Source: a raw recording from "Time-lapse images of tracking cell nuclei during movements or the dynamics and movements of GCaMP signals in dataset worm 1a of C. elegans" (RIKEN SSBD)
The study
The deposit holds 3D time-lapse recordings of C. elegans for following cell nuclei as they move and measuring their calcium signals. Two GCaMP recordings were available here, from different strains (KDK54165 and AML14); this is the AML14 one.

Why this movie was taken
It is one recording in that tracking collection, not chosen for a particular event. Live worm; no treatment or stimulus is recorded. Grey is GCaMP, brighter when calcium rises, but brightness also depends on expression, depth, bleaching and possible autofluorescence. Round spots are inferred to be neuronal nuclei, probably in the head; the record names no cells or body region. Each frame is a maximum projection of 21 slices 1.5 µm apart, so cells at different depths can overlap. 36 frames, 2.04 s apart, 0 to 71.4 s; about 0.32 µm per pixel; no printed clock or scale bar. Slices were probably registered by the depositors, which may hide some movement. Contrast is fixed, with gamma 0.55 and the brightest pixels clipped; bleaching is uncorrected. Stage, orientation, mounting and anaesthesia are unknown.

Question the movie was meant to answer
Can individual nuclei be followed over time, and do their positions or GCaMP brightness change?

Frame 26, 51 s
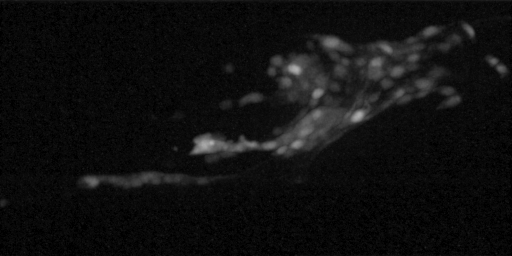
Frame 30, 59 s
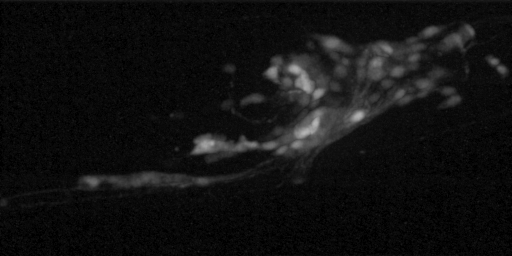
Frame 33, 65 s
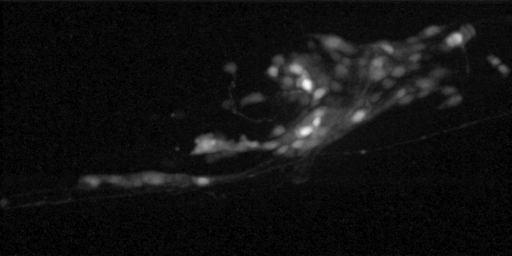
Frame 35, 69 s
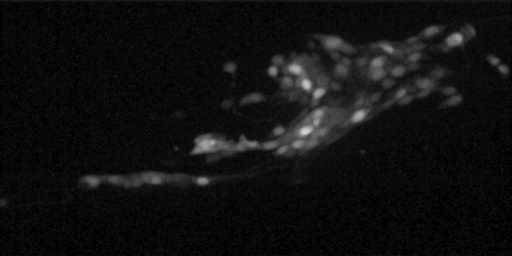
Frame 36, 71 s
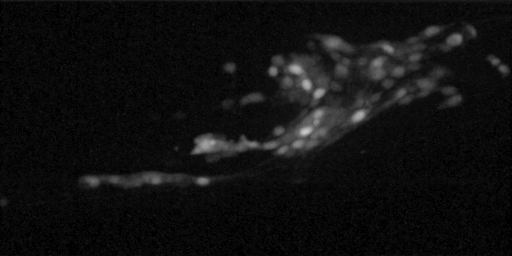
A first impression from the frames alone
One selective surge recruits a sparse, scattered set of neurons within a few seconds. Frames: the elongated ventral cell and the cluster band brighten at 57 s. By 59 to 63 s an outer-edge cell, a nose cell, a nucleus at the head end of the cord strand and several long neurites have joined. Many neighbours, including the brightest ventral nucleus, stay steady. Established: immobilised worms show spontaneous coordinated command-state switches. Inference: this could be entry into one such state, reversal-like or other. An abnormal or light-evoked discharge is also possible.

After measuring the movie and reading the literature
A sudden shared calcium surge in worm neurons
Once, about 57 seconds into a 71-second recording of one anaesthetised worm, 14 of 50 measured bright spots in the head and several nerve fibres lit up together while 21 spots stayed steady; this looks like an ordinary spontaneous brain-state switch, but the cells cannot be named and the cause was not tested.

What could not be tested comes first. There was no red channel, no separate slices, no second movie, no cell identities and no light control, so cause is inference from one event in one worm.

For most of the recording the head neurons mainly fade. From about 57 s, 14 of 50 measured bright spots rise by more than 1.3-fold, seven of them 3- to 11-fold, while 21 of 50 stay within 10%. The brightest ventral nucleus is among the steady ones. Fibres appear in the nerve ring, along the ventral cord and forward along the underside. Two of two earlier control comparisons show nothing comparable.

In-plane movement and lighting do not explain it: shifting the baseline by up to two pixels changes seven responders by at most 1.23-fold, background is flat and neighbours are steady. Tilt in depth is unlikely but not directly tested. The projection cannot create such rises in place, although it can merge overlapping cells and fibres, so counts are of spots, not cells.

The recruitment order needs caution. Nuclear onsets span frames 29 to 31. Fibre signals reach half-rise at a median of 57.9 s, nuclei at 60.9 s. Against a clean lead, only 7 of 11 fibre regions beat the fastest nucleus, and 2 of 11 when fibre pixels are chosen on late frames (median then 58.9 s). Nuclear lag would be an ordinary reason, but my lag fits do not prove it: 86% of arbitrary fibre-nucleus pairs fit as well. Projection noise would delay faint fibres rather than advance them. Volumes take 2 s, slice by slice.

The best explanation is a spontaneous switch of motor-command state (about 65%), perhaps reversal-like (about 45%). Descending fibres and scattered ganglion cells switching on together are what AVA/AVE-type activity would look like, but three weak decreases among 50 spots do not make a clear opposing group. Similar abrupt transitions in immobilised worms are documented in PMC6624016, and AVA transients accompany real reversals in PMC8439659.

The main rival is light: the depositors used a lite-1 mutant for their other strain to reduce blue-light activation, and the genotype given for this one has no such mutation. The late onset argues against a direct response, not against cumulative irritation. An anaesthetic effect is also open.

The source paper (PMC8009680) captions a video of these signals; the passages read do not describe the event. What remains new is small: another example, with fibres visible in a nuclear-indicator strain and rising on average before nuclei.

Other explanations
1. Light-evoked (LITE-1) discharge engaging the same circuit. For: 488 nm laser at 60 mW setting; the depositors used lite-1(xu7) for KDK54165 to reduce blue-light activation, and the AML14 genotype listed has no lite-1 mutation. Against: onset is near 57 s into the movie, not at its start; earlier exposure is unknown. Untested; about 18%.
2. Anaesthetic-related or abnormal discharge. For: worms #1 and #2 were anaesthetised, agent not named in the passages read. Against: selective, and most signals are falling by 71 s, though 3 of 11 nuclei were still above 90% of peak. Untested; about 12%.
3. Movement or tilt. Against: about 1 px in-plane drift, shift effect at most 1.23x against 3-10x, zero challenging movements reported for worm #2. Tilt in depth is not directly tested because the slices are projected; about 3%.
4. Illumination jump, saturation or display artefact. Against: flat background, 21 of 50 spots steady; under 1%.
5. Seizure-like global discharge. Against: 21 of 50 spots within 10%; about 1-2%.

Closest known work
Nearest: PMC6624016 (opened, passages; uses Kato et al. 2015 data). Immobilised worms, about 100 head neurons, abrupt coordinated transitions; AVA, AVE, RIM and AIB consistently active in fictive backward locomotion. Same kind of event; differs in named cells, about 15 min recordings, five animals. What is left as new here: only another example, with fibres visible in a nuclear-indicator strain and rising on average before nuclei.
PMC8009680 (opened, passages): same recording, captioned as a video; no event analysis found.
PMC8439659 (opened, passages): whole-brain recordings, moving then levamisole-immobilised, AVA labelled; AVA transients with backward movement. Differs in labels and behaviour.
PMC13661047 (opened, passages): head recordings under tetramisole, with AVA, RME, SMDD and SMDV clusters; differs in stimulus and identities.
PMC13303680 (opened, passages): NeuroPAL under tetramisole and isoflurane; AVA/AVE strongly suppressed by isoflurane. Differs in agent.
PMC10542313 (opened): membrane jGCaMP7s touch neuron, neurite half-life 16.4 s against 31 s in the cell body; a precedent for faster neurite signal decay, in an evoked single neuron. It measured decay, not rise order, and found nuclear indicators to decay faster than membrane jGCaMP7s.
PMC12135013 (opened, passages): blue-light escape circuit through AVG to AVA; basis for the light rival.
Kato 2015 and Nguyen 2016 were not opened.

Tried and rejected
Motion, illumination and saturation checks: rejected as the cause.
Are responders simply the spots that lost most signal at the start? No relation (Spearman 0.06, p=0.68).
Search for cells that switch off: only 3 weak candidates of 50.
Matching the forward process and its punctum to one nucleus: not specific.
Low-pass lag as same-cell evidence: withdrawn, since 86% of arbitrary pairs fit as well.
Fibre timing with one ROI left out: redone with all 11 and three pixel selections; effect smaller with late selection.
Maximum-projection noise floor simulated: it delays faint signals by a median 0.3-1.3 s, so it does not create the early rise; its effect on decay was not simulated.
Opening worm 1b: refused. Two searches on nuclear lag gave no direct hit; one search was not run because the limit was reached.

